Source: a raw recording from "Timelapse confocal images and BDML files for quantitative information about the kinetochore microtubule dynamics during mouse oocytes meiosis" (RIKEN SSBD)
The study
The authors film live mouse oocytes in meiosis I to ask how Aurora B/C kinase and PP2A-B56 phosphatase regulate the attachment of kinetochores to microtubules.

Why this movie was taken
It is one oocyte of a series made to follow kinetochores and chromosomes in an experiment with the Aurora B/C inhibitor AZD1152. The archive labels every oocyte in the series as treated, but untreated controls may be included, so this oocyte's treatment is unconfirmed; dose and time of addition are unknown. Green is mEGFP-CENP-C (kinetochores); red is H2B-mCherry (chromosomes). Microtubules are not labelled, so attachments cannot be seen directly. Single panel: confocal maximum projection of 17 planes 1 µm apart, so depth is lost; 30 µm field around the chromosomes, not the whole oocyte; 0.059 µm per pixel (enlarged 2x). There are 151 consecutive time points in five joined segments; interval and real times are unknown. File order was reversed so that time should run forwards (inferred). The field seems to be re-centred during imaging: sudden whole-field shifts are probably not chromosome movement, and chromosomes can leave the imaged volume. Contrast is fixed, without registration or bleaching correction; faint speckle is noise.

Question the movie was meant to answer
How do the arrangement and positions of kinetochores and chromosomes change, if at all, over the recording?

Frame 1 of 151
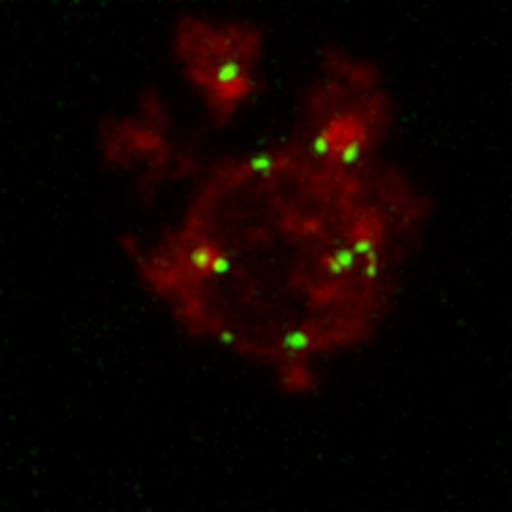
This is a mouse oocyte in meiosis I, seen through its chromosomes (H2B-mCherry) and the inner kinetochore protein CENP-C (mEGFP). A mouse oocyte carries 20 bivalents, each a pair of homologues joined by crossovers. The two sister kinetochores of each homologue normally act as one unit, so a bivalent should be pulled toward opposite poles through two such units. After nuclear envelope breakdown, a spindle without centrosomes forms around the chromosomes, and early attachments are often wrong. Aurora B/C destabilises them by phosphorylating kinetochore proteins, while PP2A-B56 opposes it, so blocking the kinase should disturb correction; whether this oocyte received inhibitor is unconfirmed.

The oocyte now appears to be in prophase I, in the germinal vesicle stage or at its very end. Its chromatin is still diffuse, without distinct bivalents, and much of it forms a shell about 10 µm across around a darker centre, probably the nucleolus. CENP-C sits in only about a dozen foci of unequal size, several beside dense chromatin and along this shell. That is far fewer than 40 homologue-level kinetochores, so many centromeres are probably clustered in chromocentres, although projection overlap or chromosomes outside the volume could also lower the count. Nothing here suggests spindle-driven alignment yet.

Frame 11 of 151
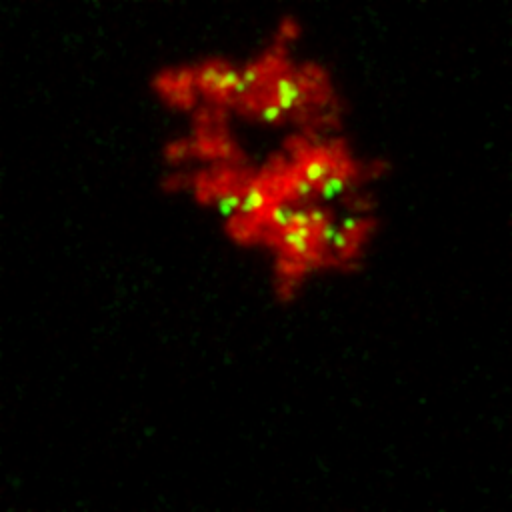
The oocyte has probably just passed germinal vesicle breakdown and entered prometaphase I, although the nuclear envelope is unlabelled. Through frame 7 the chromatin shell persists while the surrounding chromatin draws into narrower masses. By frame 8 the shell has gone and the chromosomes are packed into an irregular mass with projecting arms. This abrupt loss supports the shell having enclosed the nucleolus, which has probably disassembled as CDK1 activity rose. H2B looks much brighter because a nearly unchanged total signal now fills a smaller area, which fits condensation and gathering, with added overlap in projection.

The chromosomes then pull closer together: the outlying mass has joined the rest by frame 11. Early microtubules or actin could be gathering them, but neither is labelled. CENP-C now resolves into at least 25 foci, some paired or in short chains, which supports the earlier idea that centromeres were clustered and are now separating, though chromosomes entering the volume could contribute. Kinetochores show no common axis or plate yet.

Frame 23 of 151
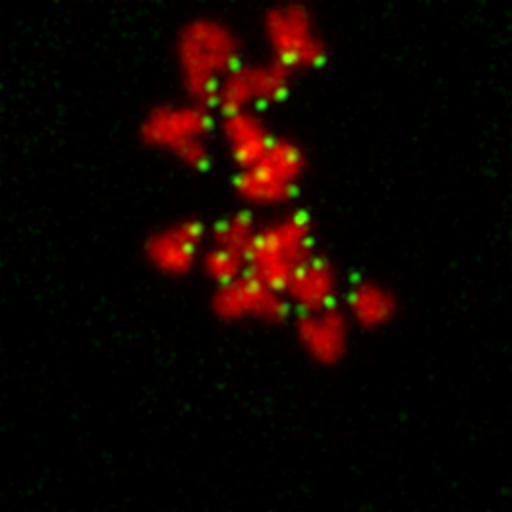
The oocyte has moved further into prometaphase I: its bivalents are separating into individual chromosomes, and the set is spreading out. The irregular mass of frame 11 becomes smooth, compact bodies, consistent with continuing condensation. CENP-C clusters loosen first, by about frames 13 to 15, and 36 or more mostly single foci now resolve. That is close to the 40 expected if each homologue's sister kinetochores act as one unit, so the centromeres have left their earlier clusters.

From about frame 13 the set lengthens, from about 17 to 21 µm, and a gap opens between two groups. Many peripheral bivalents point their arms outward and their kinetochores inward; one V-shaped bivalent carries a focus at the inner end of each limb, as expected for telocentric mouse chromosomes. In other mouse oocytes, microtubules sorting within a ball-shaped spindle let chromosomes move along its surface toward the rim [PMC12457643]; the same may be happening here, perhaps with chromokinesins pushing the arms out. Facing one side, these kinetochore pairs do not look bioriented, which is normal this early and says nothing about inhibition.

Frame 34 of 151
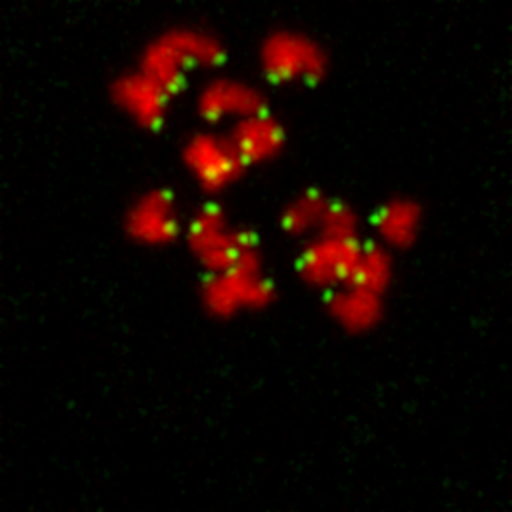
The oocyte is still in prometaphase I, and its bivalents are redistributing from an elongated cluster into a wider, looser array. The set shortens from about 21 to 18 µm while widening from about 15 to 18 µm. The larger crowded group splits in two by about frame 29, and a compact central group turns, then opens into two bodies by frame 34. About 38 CENP-C foci now resolve, strengthening the one-focus-per-homologue reading.

Most peripheral bivalents still point arms outward and kinetochores inward. This could be an early ring-like prometaphase belt around a central microtubule mass, as described in other mouse oocytes, but the ring is incomplete.

Several bivalents have opened into arches with a focus at each end. One peripheral pair separates from about 1.2 to 1.9 µm, while another draws closer. Microtubules may be starting to pull homologous kinetochores apart, but a bivalent tilting in projection would look similar. The pairs share no common axis, so biorientation is not yet evident.

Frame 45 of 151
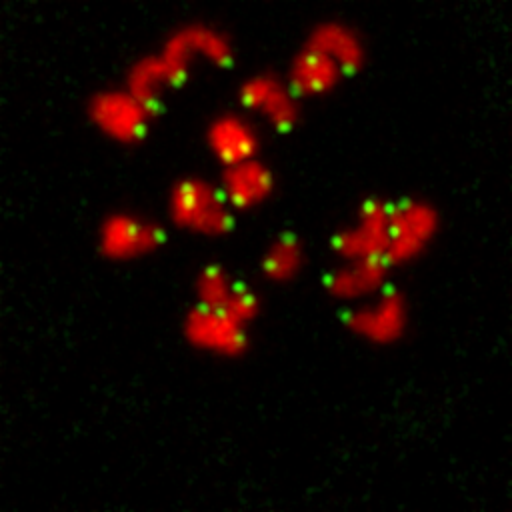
The oocyte is still in prometaphase I, and its bivalents keep spreading and moving past one another without forming a plate. The set grows from about 18 × 18 to 21 × 20 µm. The motion is individual: a small bivalent leaves the large crowded group by frame 36, the compact central group turns and breaks up, and another bivalent leaves its neighbours by about frame 41 to join one from that centre. CENP-C foci now fit about 20 pairs, counting touching foci as two, so nearly all bivalents are probably in the volume.

Peripheral arms still mostly point outward, but several bivalents remain inside, so the prometaphase belt is incomplete. At one edge, arched bivalents now lie end to end, with neighbours' kinetochores touching, perhaps along a shared microtubule bundle.

The well-resolved inner arch turns, but its kinetochores stay roughly 2.6 to 3 µm apart. That argues against steadily rising bipolar tension on this bivalent, although depth is lost. Kinetochore pairs still share no axis.

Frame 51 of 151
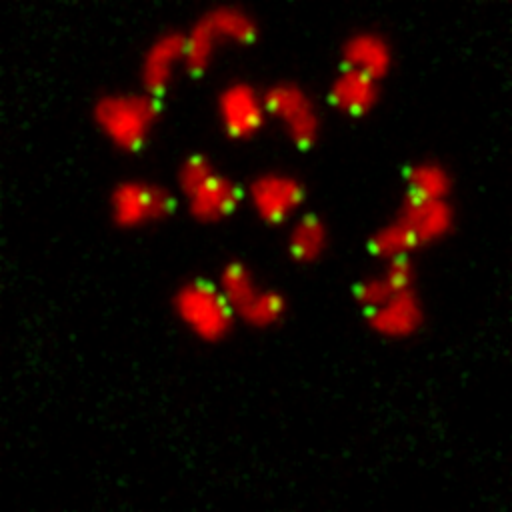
The oocyte stays in prometaphase I, and its bivalents now mainly rearrange locally: the set measures about 21 × 20 µm, so overall spreading has nearly stopped. Two touching central bivalents part, their centres going from about 2.7 to 5.4 µm, and one nears the small inner bivalent. A V-shaped bivalent pulls clear of its neighbours, whose four kinetochores now gather on their inward face, and the crowded group stretches from about 8 to 10 µm into a chain. Neighbours moving differently suggests local microtubule forces on individual kinetochores or arms, not one spindle-wide pull.

Among the end-to-end arches, one joint's touching kinetochores separate to about 1.6 µm while the other joint stays close. Any shared microtubule bundle, as guessed earlier, is therefore not binding both joints firmly.

The inner arch's kinetochores remain roughly 3 µm apart, still without clear evidence of rising tension. Pairs share no axis and several bivalents remain inside, so neither a plate nor a complete belt has formed.

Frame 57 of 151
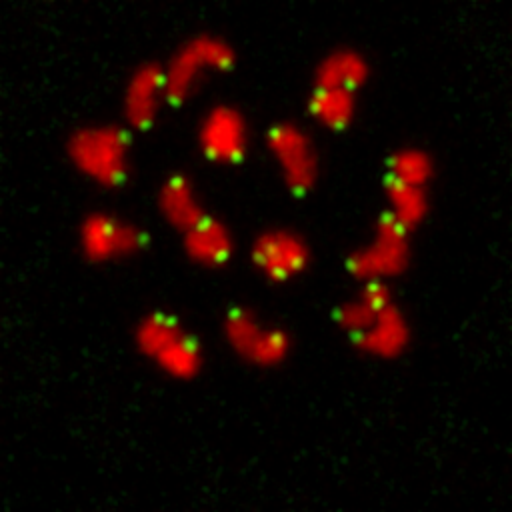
The oocyte remains in prometaphase I, but several bivalents are now stretching, perhaps as microtubules begin to pull their homologous kinetochores apart. The inner arch straightens into a rod and its CENP-C foci separate gradually from about 2.9 to 3.7 µm, so the earlier lack of rising separation no longer holds for this bivalent. Two central bivalents turn end to end, their pairs widening from about 1.6 to 2.9 and 1.0 to 2.1 µm, mostly after frame 54. Bivalents rotating into the image plane would also widen the pairs, so tension is suggested, not shown.

The response is not shared: the large peripheral arch and the V-shaped bivalent keep their spacing, and axes still differ. The crowded group lengthens from about 10 to 12 µm, with neighbours' kinetochores meeting along it. The small inner bivalent slides onto a neighbour by frame 55, probably overlapping in depth.

Overall size barely changes, and no plate has formed.

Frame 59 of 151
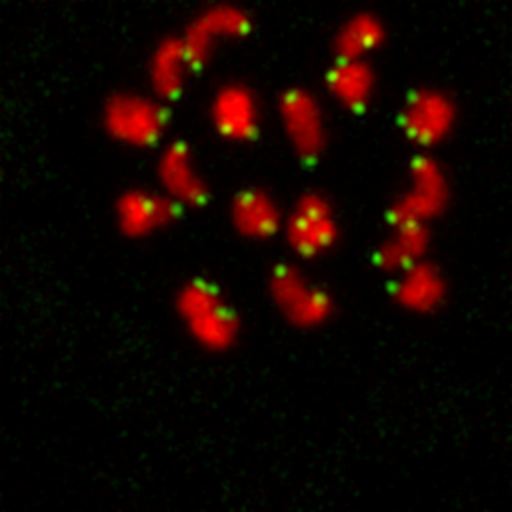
The oocyte remains in prometaphase I, with its bivalents exchanging neighbours rather than lining up. The two central end-to-end bivalents part: their touching kinetochores separate to about 1.4 µm by frame 58 and 2.7 µm by frame 59. Yet their homologous pairs stay wide, one near 2.1 µm, the other about 3.3 µm (from 2.9), so mutual contact was not what held them extended. One then approaches a peripheral bivalent, with facing kinetochores going from about 3.6 to 1.5 µm. Short-lived sharing of microtubule bundles could explain this swap, but overlap in projection could mimic contact.

Similar exchange occurs elsewhere: the crowded chain breaks after frame 58, its outer pair gathering four kinetochores on its inward face, while the loosened joint between edge arches closes from about 1.5 to 0.9 µm.

The inner rod stays extended at about 3.7 to 3.9 µm, consistent with sustained tension but not proof. Kinetochore axes still differ, and no plate has formed.

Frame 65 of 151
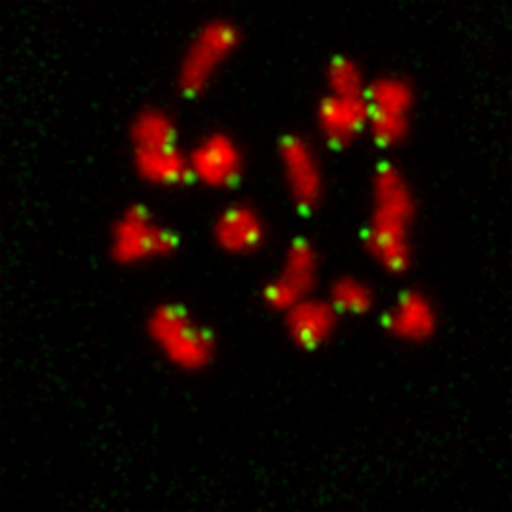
The oocyte remains in prometaphase I, with individual bivalents gaining or losing extension independently. The large peripheral arch, earlier unresponsive, straightens into a rod. Its kinetochores first draw together, then separate to about 4.0 µm, mostly after frame 62. Its former end-to-end neighbour does the opposite: its CENP-C foci close from about 2.4 to 0.7 µm, and their joint opens to nearly 3 µm. One reading is that the rod is gaining opposing pulls while the neighbour loses them or turns both kinetochores the same way, but tilting in depth could mimic either change.

The inner rod stays extended at about 4 µm, making sustained tension more plausible. Below it, three central bivalents collide by frame 62 and separate by frame 65, one as a rod nearly in line with the inner rod; their identities are uncertain through the overlap.

Several rods now run at roughly similar angles, yet other pairs differ and many kinetochores still lie side by side. A common spindle axis remains unproven, and no plate has formed.

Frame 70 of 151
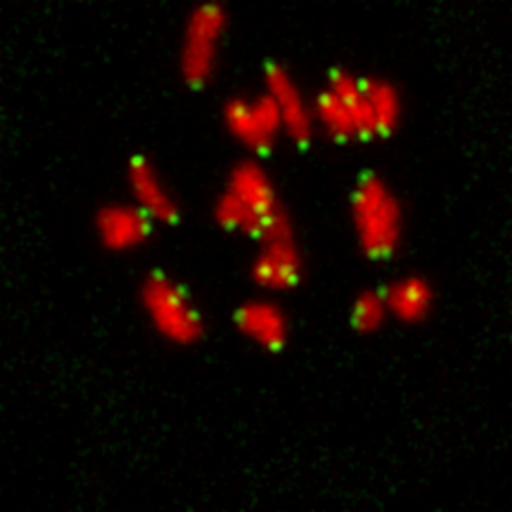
The oocyte, still in prometaphase I, now has more bivalents extended along roughly similar directions, the best hint so far of a common spindle axis. At one edge, a bivalent draws out of a Y-shaped pair as its CENP-C foci separate steadily from about 2.6 to 4.0 µm. A bulky inner bivalent widens from about 1.8 to 2.7 µm, while the inner rod fluctuates near 4 to 4.5 µm before reaching 5 µm in frame 70. In the crowded group and the overlapping edge rods, kinetochores sort to opposite ends of neighbouring bodies. Opposing microtubule pulls would explain these changes together better than independent tilting, though attachments remain unseen.

An outer pair moves about 6 µm inward, fastest from frame 69 to 70, with its four kinetochores leading and arms trailing. This suggests force at kinetochores, perhaps along microtubules. It then overlaps a central rod.

Several bivalents still hold kinetochores side by side, and centres remain scattered across about 20 µm: orientation is improving before congression, with no plate.

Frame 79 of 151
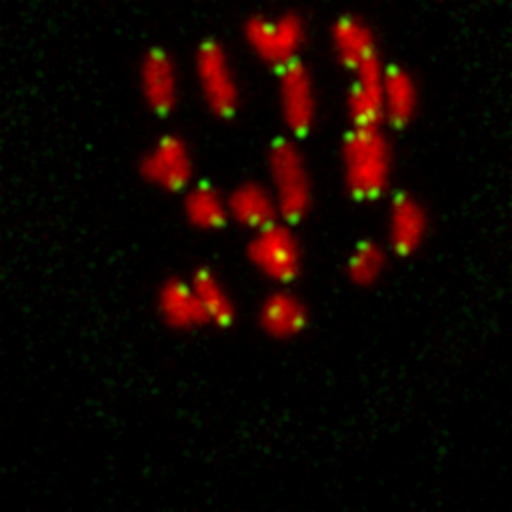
The oocyte, still in late prometaphase I, is now probably organised by a bipolar spindle: most bivalents share one long axis, so the common axis that was only hinted at before is well supported. The outer rod swings into line by frame 73 and the right-edge bivalent follows, its CENP-C foci going from about 1.8 to 3.1 µm apart. A second central rod emerges from overlap by frame 75, extended to about 4.6 µm. Random tilting would not align so many bivalents; opposing pulls on homologous kinetochores would.

The set narrows across this axis from about 20 to 17 µm, perhaps as the spindle becomes more barrel-like, but stays about 19 µm long. Congression lags: the heart-shaped bivalent and the left rod move toward one end, while the outer rod moves inward. The crowded group draws into an end-to-end chain.

The inner rod shortens from 5 to about 4.1 µm, so stretch is not simply rising. The small inner bivalent still holds its kinetochores side by side, about 1.1 µm apart, and may not be bioriented.

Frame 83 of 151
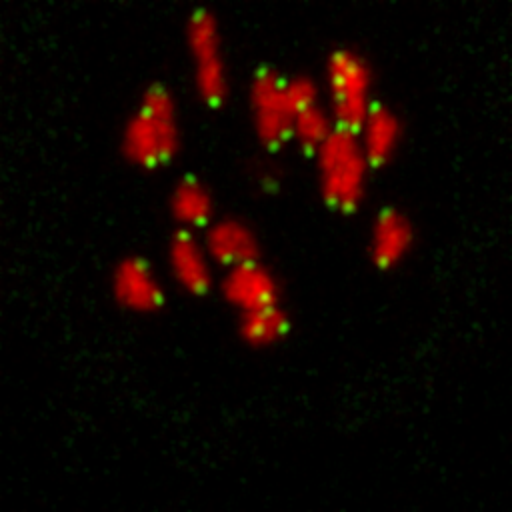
The oocyte, still in late prometaphase I, has begun partial congression: bivalents that lay end to end along the probable spindle axis now slide side by side. At the left edge, a rod moves inward until its centre is only about 1 µm along the axis from its bulky neighbour's, down from nearly 5 µm. The heart-shaped bivalent reverses its drift toward one end and comes to overlap the inner rod. Microtubule motors or unequal opposing pulls could drive this sorting, but neither is labelled.

One rod does not join. It moves outward as its CENP-C foci separate steadily from about 4.1 to 5.1 µm, consistent with strong bipolar tension without centring. Stretch and alignment are therefore separable here.

The second central rod dims and disappears except for a faint focus, probably leaving the imaged volume. The small inner bivalent joins the crowded group by about frame 82, then can no longer be resolved. The emptier centre is thus not proof of a belt, and no plate has formed.

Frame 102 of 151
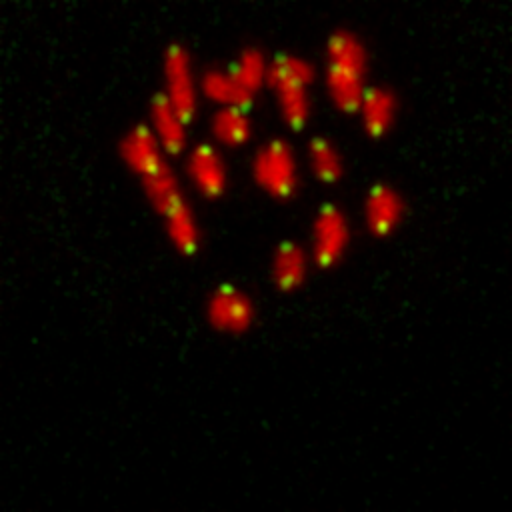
The oocyte remains in late prometaphase I, but more bivalents now appear bioriented: most well-isolated pairs lie near one shared axis, with CENP-C foci about 2 to 3 µm apart. Opposite the crowded group, other bivalents line up end to end in a long curved chain by about frame 86, and its far end comes loose by frame 91. A bright bivalent freed there has nearly superimposed kinetochores until frame 93; they are about 2.3 µm apart along the axis by frame 96. It then travels about 4 µm relative to the rest of the set, reaching the centre by frame 99. This fits biorientation followed by congression, although end-on rotation contributes to the apparent separation.

The lowest bivalent lags, with both kinetochores facing the set. They later separate to about 1.4 µm, a possible start of reorientation. The outer rod shortens from 5.1 to about 4 µm, so strong stretch was not lasting. A dim body reappears centrally by frame 84, supporting the earlier out-of-volume loss, but it has faded again by frame 93. Centres still scatter along the axis, so no plate has formed.

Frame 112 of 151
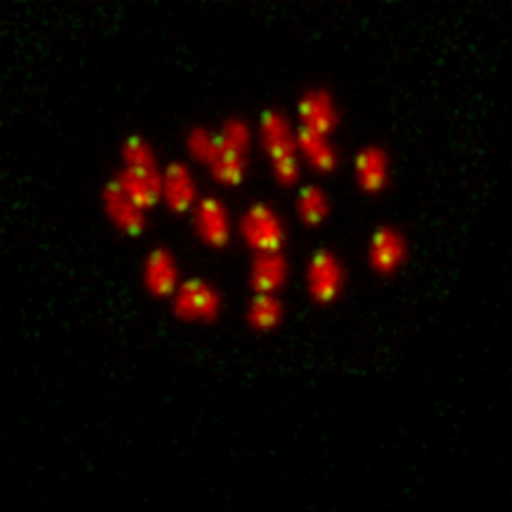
The oocyte, still in late prometaphase I, is gathering its bivalents toward the spindle's middle: the set shortens along the probable axis from about 18 to 14 µm, mostly by frame 107, while widening slightly. Kinetochore spacing changes little at first, so the early flattening probably reflects congression, with the lowest bivalent catching up and the left chain breaking into bodies lying more side by side.

After about frame 109, several aligned pairs shorten together, from about 2 µm or more to 1.3 to 1.5 µm. Tilting of the whole spindle into depth could do this, so it does not show loss of tension.

A CENP-C focus appears beside the bulky inner bivalent at frame 103 and moves past it; a body emerges below by frame 112. This is probably a bivalent entering from outside the volume, perhaps the central one that faded earlier. The lowest bivalent's kinetochores remain only about 1 µm apart, so its suspected reorientation has not progressed. Centres still form several tiers, not a plate.

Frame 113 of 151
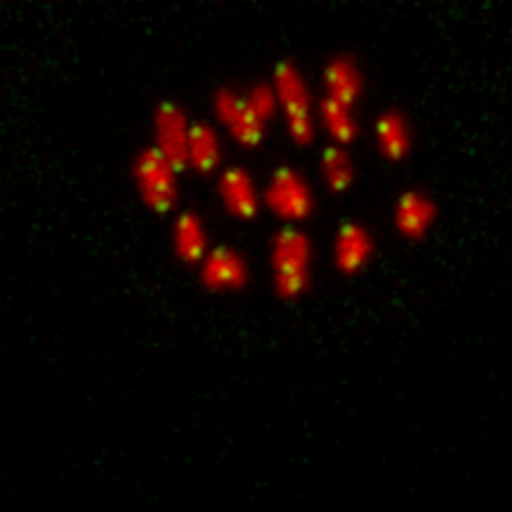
The oocyte, still in late prometaphase I, reshuffles a few neighbouring bivalents without further congression. The set stays about 14 µm long and 18 µm wide. All bivalents shift together by about 2.5 µm, which probably reflects re-centring rather than spindle movement.

Relative to that shift, the body that recently emerged below the bulky inner bivalent slides over 1 µm along the probable spindle axis. Its upper CENP-C focus leaves the bulky bivalent's lower focus, opening a gap of nearly 1.9 µm, while its lower one appears to merge with that of the bivalent beneath. In the left group, another bivalent slips about 1 µm off the long rod onto its outer neighbour. Motors or unequal pulls along the axis could drive these partner changes, although stacking in depth could mimic contact.

Most isolated kinetochore pairs change by only 0.1 to 0.3 µm, without a shared trend, so the earlier shortening is not clearly continuing. No plate has formed.

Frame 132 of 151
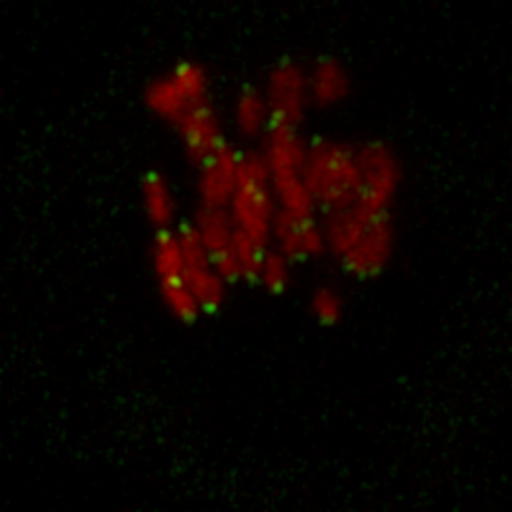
The oocyte probably passes through metaphase I, while its spindle swings nearly end-on to the view, then back toward side-on. Most bivalents foreshorten together into rounded bodies by frames 119 to 123, their CENP-C foci closing from about 2 µm to 0.8 µm or less, some into a single spot; they then lengthen together, to about 3 µm or more by frame 129 and nearly 4 µm in one clear rod by frame 131. One rigid tilt explains this better than every bivalent losing and regaining tension at once, and it supports the tilt proposed for the earlier shortening.

Near end-on, bivalents fill a disc about 16 × 14 µm with a few inside, as a broad belt or plate would, although depth is lost. The "tiers" I took as ruling out a plate may therefore have been partly an obliquely viewed disc.

By frame 131 many stretched bivalents form an overlapping band with kinetochores at opposite ends, supporting biorientation, yet a V-shaped bivalent and a few others lie off it. Anaphase I is probably starting at frame 132: a thin rod with CENP-C at both ends in frame 131 has given way to a short detached body with CENP-C only at its outer tip, as a freed homologue would look. Most other bivalents still look joined.

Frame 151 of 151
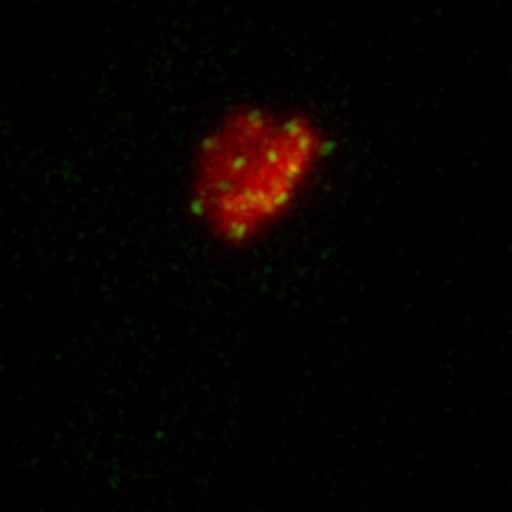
The oocyte goes through anaphase I: most homologues separate between frames 132 and 133, and one set ends packed in a telophase-like mass. At frame 133 two sets of short bodies already lie nearly 12 µm apart, where stretched bivalents overlapped one frame earlier. By frame 134 the fully visible set carries CENP-C mostly on its poleward ends, as if kinetochores were leading. Separase cleavage of arm cohesin probably released the homologues nearly together.

Two bodies still lie between the sets at frame 134, each with its CENP-C facing that same set; counted with it, they bring its foci close to 20. They are probably lagging homologues, and one is still nearer the opposite set. Faint H2B remains between the sets at frame 135, when they are about 15 µm apart, but the laggards' fate is not seen.

One set packs into a mass by frame 141, which tightens from about 10 to 8 µm. Its roughly 20 foci at frame 145 fit one set of homologues with sister kinetochores still paired. Another chromatin mass at least 20 µm away is probably the partner set; polar body extrusion is not visible.

Halving the set supports the inferred time direction. Anaphase followed without an unambiguous tight plate, but tilt and unconfirmed treatment prevent attributing that to Aurora inhibition or judging segregation accuracy.

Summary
Meiosis I separates homologous chromosomes, which requires each bivalent's two homologue-level kinetochores to be pulled toward opposite spindle poles. At frame 1 this oocyte has diffuse chromatin around a probable nucleolus and about a dozen CENP-C foci, probably clustered centromeres. The shell is gone by frame 8, when the chromosomes condense and gather. By frame 34 about 38 foci resolve, close to the 40 expected from 20 bivalents. The bivalents spread to about 21 × 20 µm by frame 45, many with kinetochores facing inward. From about frame 51, bivalents stretch individually, and by frame 79 most share one axis, the best evidence for a bipolar spindle and biorientation. Partial congression follows, and the set shortens from about 18 to 14 µm between frames 102 and 112. A probable spindle tilt obscures frames 109 to 129. Anaphase I probably starts at frame 132 with one detached homologue; two separate sets are clear at frame 133, with two probable laggards between them at frame 134. One set is packed by frame 141 and still compact at frame 151.

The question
The movie answers the descriptive question partly. It clearly shows kinetochores going from clusters (frame 1) to scattered, mostly inward-facing pairs (23 to 51), then to opposite ends of bivalents along a common axis (79 to 102), and finally to separated groups (133 to 151). Congression is less clear: centres remain scattered at frame 102, and depth loss and tilt leave the plate at frames 112 to 132 ambiguous. Chromosomes leaving the volume prevent a full count, and the laggards' fate is not seen, so segregation accuracy is unknown. Three other oocytes of the series differ: L8 also separates its homologues within a few frames, whereas L10 and L12 draw into elongated chromatin masses without clean separation in the frames seen. This oocyte resembles L8, but none has a confirmed treatment. The movie therefore does not show what Aurora B/C does; attachments are unlabelled and real time is missing too.

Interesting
1. Kinetochores of neighbouring bivalents repeatedly meet end to end, then part (frames 45 to 59 and about 86 to 91). They may briefly share microtubule bundles. Confidence is low to moderate because projection mimics contact. Three-dimensional kinetochore tracking with labelled microtubules, plus fixation for cold-stable fibres, would test this.

2. Stretch and centring come apart: between frames 79 and 83 one rod moves outward while its CENP-C spacing rises from about 4.1 to 5.1 µm. Opposing pulls may not be enough to centre a bivalent. I am fairly sure of the movement but less sure of tension. Three-dimensional distances and perturbation of chromokinesins could separate pulling from centring forces.

3. Anaphase, evident at frame 133, follows at once after a few bivalents lie off the main band at frames 129 to 131, and two probable laggards follow at frame 134. The spindle checkpoint may tolerate uncentred bivalents; in other oocytes its response to a few misaligned chromosomes is weak [PMC3898714]. Confidence is low because tilt could explain their positions. Full-depth imaging with Mad2 and a securin or cyclin B reporter, in confirmed treated and control oocytes, would test it.

